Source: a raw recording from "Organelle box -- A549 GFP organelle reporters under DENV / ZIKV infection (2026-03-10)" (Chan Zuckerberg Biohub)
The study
Live A549 human lung adenocarcinoma cells, each well carrying one GFP-tagged organelle marker, were imaged every 6 h on a spinning-disk confocal in two uninfected replicate wells, a Dengue-virus well and a Zika-virus well. For this marker there are 31 uninfected fields (wells A3, B3), 16 Dengue (C3) and 15 Zika (D3).

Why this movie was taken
It is one uninfected control field, well A3, for comparison with infected wells; it was not chosen for what it shows. Left: GFP-tagged ACTB (actin cytoskeleton marker), maximum projection that may not span the whole cell depth, reduced in size, gamma 0.7, fixed contrast; the brightest parts can saturate. Right: label-free phase from brightfield, one plane. Scale 0.353 µm per pixel. Four frames, at 0, 6, 12 and 18 h after the first; filming began a few hours after virus was added to the infected wells. Cells can move, divide or detach unseen between frames. No channel reports infection, predicted nucleus and membrane channels are not shown, and bleaching, drift and focus are uncorrected. Fields of one well may overlap and are not independent replicates.

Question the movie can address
What do cell shape, cell number and the GFP-ACTB signal look like over 18 h without virus?

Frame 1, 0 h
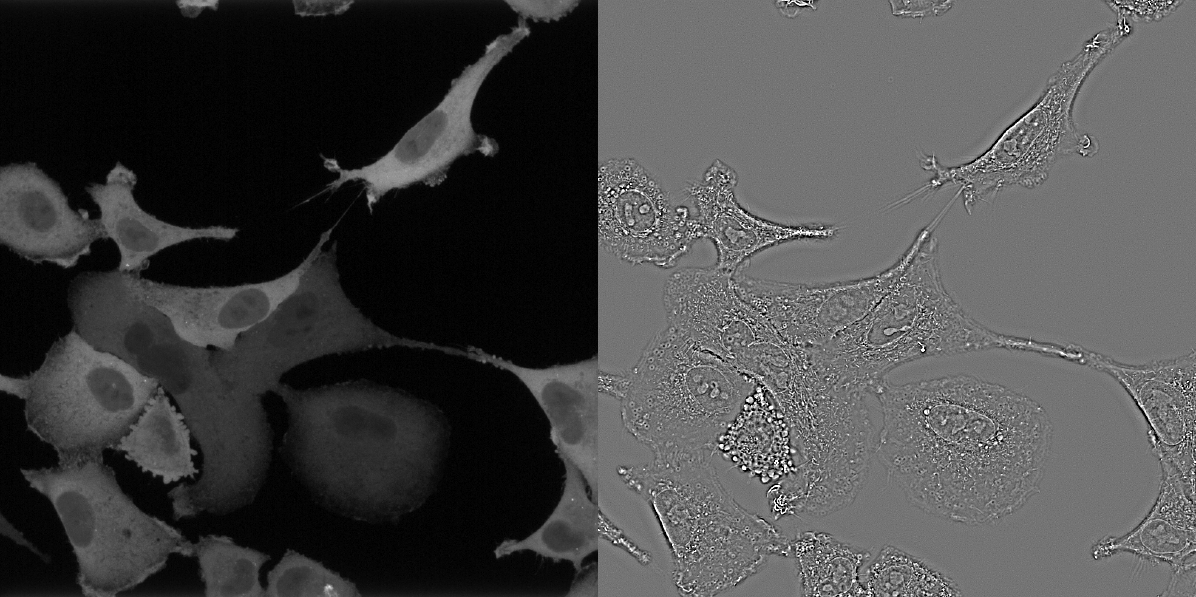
These A549 cells, lung epithelial tumour cells, are spread on open substrate, and actin sets their shape. Monomers assemble into filaments that push the cell edge outward, while myosin pulls on filaments in the cortex and retracts the rear. GFP-ACTB reports monomer and filament together. Here it fills the cytoplasm as a haze with few distinct stress fibres, so much of the tagged actin is probably unpolymerised or in meshwork too fine to resolve. Nuclei are dimmer, consistent with the active export of actin by exportin-6 known from other cells [PMC6694222].

The culture is sparse, with cells covering about a third of the field, and most look healthy. Some are broad and flat; others are elongated, with brighter ruffled tips and thin fibres, probably retraction fibres, that suggest migration. Tagged-actin level varies between neighbours: a very large, dim cell in the cluster appears to hold two or more nuclei, perhaps after failed cytokinesis, although overlapping cells could look the same. Its dimness may reflect low expression or thinness.

One small cell wedged in the cluster is covered in blebs, where membrane bulges from a contracting or weakened cortex. It could be dying, finishing division or only temporarily contracted; later frames may tell. Without virus, this field will show how much shape, number and actin signal vary anyway.

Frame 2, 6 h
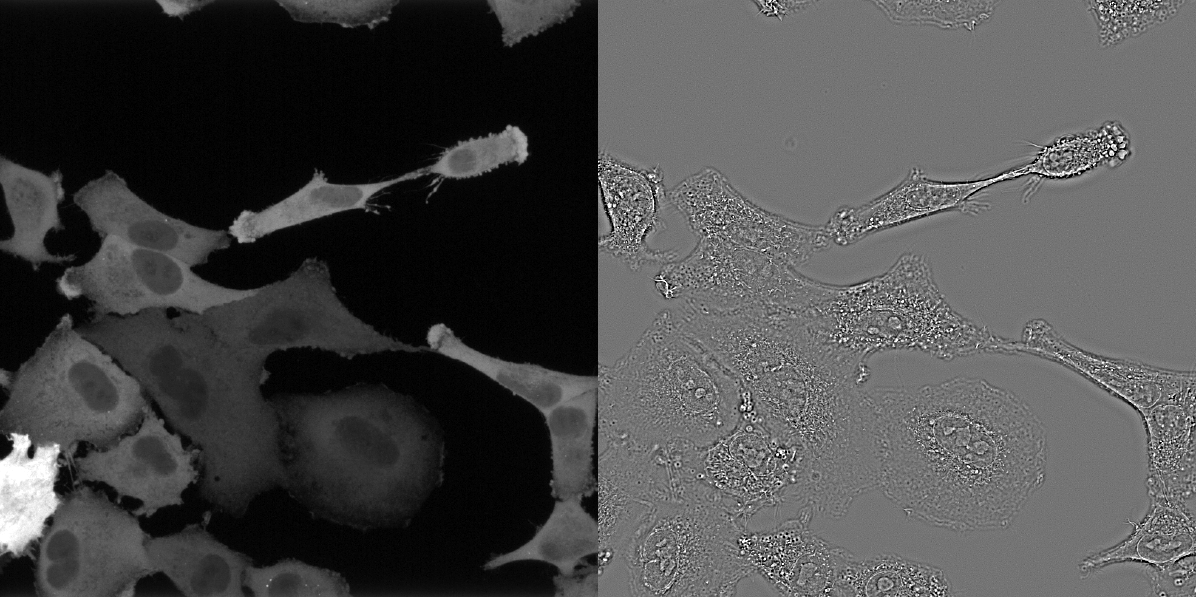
The cells keep remodelling and crawling over these 6 h. The blebbing cell has spread: most of its blebs are gone, its footprint has grown from about 490 to 730 µm² and its nucleus is clear and larger. That argues against death; its cortex has probably regained its hold on the membrane and new adhesions have flattened it, whether after division or a passing contraction. Its actin signal is slightly dimmer, as expected if the cell is thinner.

The spindle cell atop the cluster has carried its nucleus about 33 µm, away from the tip it had extended toward the elongated cell; a bright, actin-rich tip now leads and a tapering tail trails. Where that elongated cell lay alone, two smaller cells of similar brightness now form a near mirror image: each has a ruffled or blebbing cap at its outer end, and a strand under 2 µm wide joins them. Together they hold about the same tagged actin as the single cell did, split roughly 57 to 43. They are therefore probably its daughters, crawling apart on a last bridge; a neighbour moving in should have added signal, though the division itself fell between frames.

A flat cell at the cluster's edge has pulled in and thickened. The dim giant's two nuclei remain side by side in continuous cytoplasm, strengthening the binucleate reading. An extremely bright cell at the field border, probably a migrant, shows how widely tagged-actin level can vary without virus.

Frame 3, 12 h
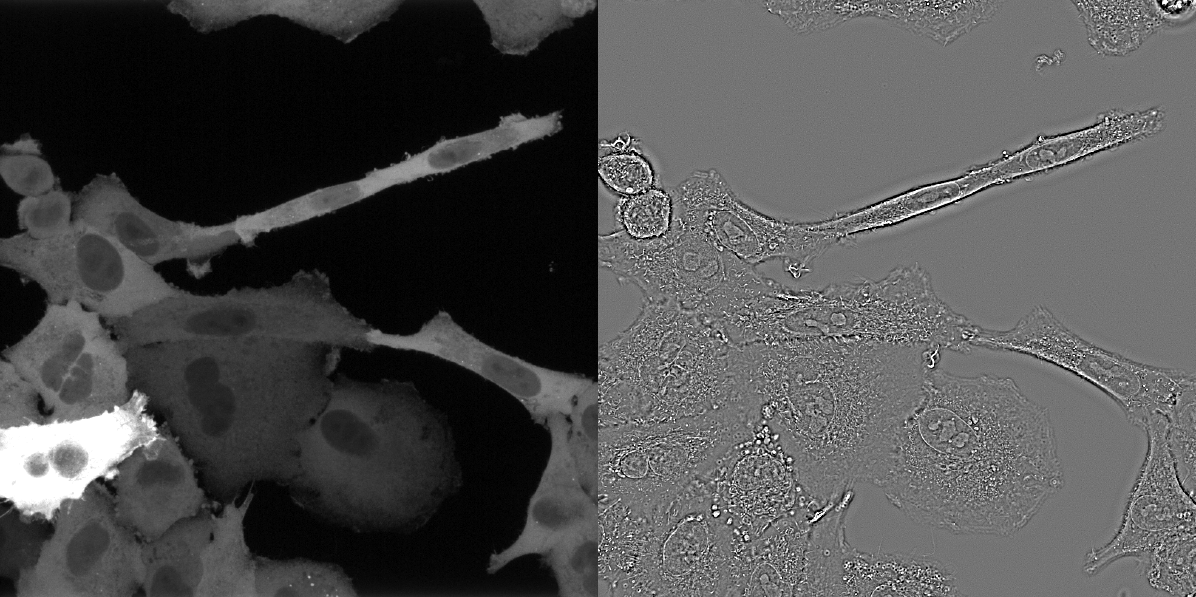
A cell at the cluster's edge has probably just divided: where the thickened cell lay, two small, round, refractile cells now press together. Both have dim nuclei, so their nuclear envelopes have probably re-formed, and the cortex has not yet relaxed enough for them to flatten.

The two elongated cells have not separated. Their thin strand has thickened to about 7 µm, making a nearly uniform rod with two nuclei. Their combined actin signal has risen only about 6%, so no third cell has joined; either the ends now overlap or an incomplete division is rejoining, and these frames cannot tell.

The very bright cell has pushed into the cluster, with ruffles and spikes at its front, where actin assembly probably drives advance. It holds two unequal nuclei. Just above it, a cell with one oval nucleus of about 230 µm² has been replaced by two lobed nuclei of roughly 120 to 135 µm² each, facing each other across a narrow actin-bright seam. Two half-sized nuclei fit a recent mitosis. The seam may be the border between daughters or only cytoplasm in a cell that failed to cleave, and the lobes could mean faulty segregation or nuclei still reshaping. The dim giant's nuclei now look like three lobes, so irregular nuclei occur here without virus. The formerly blebbing cell remains spread but still carries a fringe of blebs along its edge.

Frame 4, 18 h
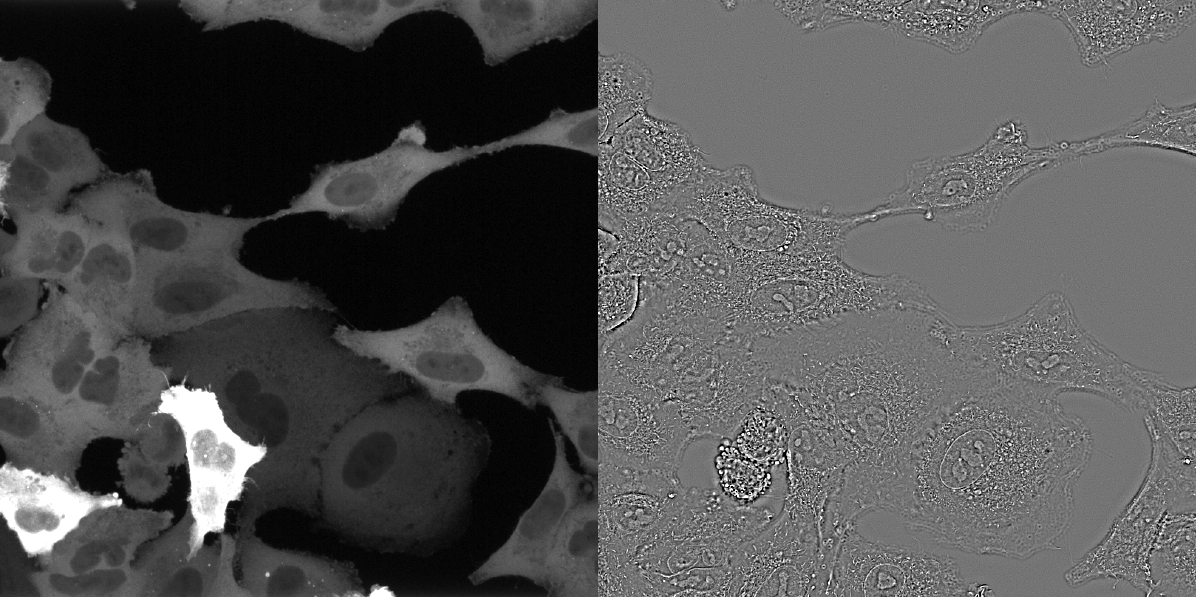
The elongated pair has pulled apart: each cell has its own nucleus, and only a narrow strand joins them. The nearer one has flattened and spread broad, thin edges, so its actin is probably now pushing outward rather than holding a rod. It is dimmer per area, while the dim giant and its broad neighbour are not, which points to thinning rather than bleaching. The rod was therefore probably two cells whose ends overlapped; they may still be sisters.

Near the earlier round pair, two nuclei now lie close together in flattened cytoplasm, as expected if the daughters spread after division.

The small cell in the cluster has lost its spread shape. In its place two rounded, blebbing bodies press together, each with its own dimmer, nucleus-like centre, and a gap has opened beside them. This most resembles daughters just after division, a stage when blebbing is common in other cells [PMC6933522]; contraction or death with fragmentation remains possible at 6 h spacing.

Single nuclei have become pairs elsewhere too. Where the spindle cell held one oval nucleus of about 280 µm², two facing lobed nuclei of about 160 to 200 µm² lie in similarly bright cytoplasm, and two kidney-shaped nuclei replace a single one near the very bright cells. These are probably recent divisions, completed or not. The earlier seam-split pair persists, still lobed but larger. Two very bright cells with lobed nuclei occupy the area where one lay, either daughters or a migrant. Uninfected cells thus vary widely in shape, nuclear form and tagged-actin level.

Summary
These A549 cells shape themselves through opposing actin machines: filament assembly pushes edges outward, while myosin pulls on the cortex and retracts tails. GFP-ACTB stayed mostly a cytoplasmic haze, with ruffles and spikes at active edges and dimmer nuclei, so it reports cell form better than individual filaments.

At 0 h the sparse cells were mostly flat or elongated. By 6 h one blebbing cell had spread, and two linked cells lay where one elongated cell had been. These are probably its daughters, because together they held the same total tagged actin. At 12 h they formed a rod with two nuclei, while a small round pair at the cluster's edge had probably just divided. By 18 h the rod cells had drawn apart and the nearer one had flattened. The round pair had probably spread too, and the formerly blebbing cell had given way to two rounded, blebbing bodies, probably daughters. Several single nuclei had by then been replaced by facing pairs. Meanwhile a dim multinucleate giant and its broad neighbour stayed flat, and the gap between them closed as the cluster grew more crowded.

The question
The movie answers it partly. Without virus, shape is varied and changeable: cells elongate, round, bleb and flatten (all frames). GFP-ACTB remains diffuse, with large differences between cells and no obvious field-wide reorganisation; very bright cells are seen from 6 h. The nearer rod cell is about a fifth dimmer per area once spread at 18 h, as thinning would predict; bleaching is an unlikely cause, since the dim giant and its neighbour kept their brightness. Cells cover about 35, 40, 47 and 57% of the field at 0, 6, 12 and 18 h, and cover also rises in two other uninfected fields, one from each well (about 45 to 60% and 42 to 64%). Division, spreading and entry across the borders probably all contribute, so this is not a growth rate. One field with 6 h gaps cannot measure death or represent all uninfected cells, and says nothing by itself about virus effects.

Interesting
1. In at least three places a single oval nucleus was replaced within 6 h by two smaller nuclei facing each other (12 and 18 h), most of them lobed. Recent mitosis is the simplest reading. Neighbouring cells with one nucleus each can be mistaken for one binucleate cell [PMC11755469], and in the other uninfected well a similar seam-split pair later shows a gap between two cells. Normal daughters and failed cleavage therefore both remain possible here, and the lobes may reflect missegregation, slow nuclear reshaping or cytoskeletal pressure. A membrane marker with a chromatin and nuclear-envelope marker, imaged in depth every few minutes, would separate these.

2. The small cluster cell blebbed at 0 h, spread by 6 h while keeping some edge blebs to 12 h, and was replaced by two blebbing bodies at 18 h. If it is the same cell, its contraction was reversible at least once. I am fairly confident of the recovery; division is the likelier ending, but death or contraction is not excluded. Frequent imaging with a caspase reporter and a DNA dye would tell.

3. The brightest cells have spiky, ruffled edges and appear mobile. High tagged-actin level might alter protrusion, or ruffles may simply be easier to see in bright cells; this is a weak guess. Tracking speed against GFP level across many fields, with untagged cells stained for F-actin, would test it.

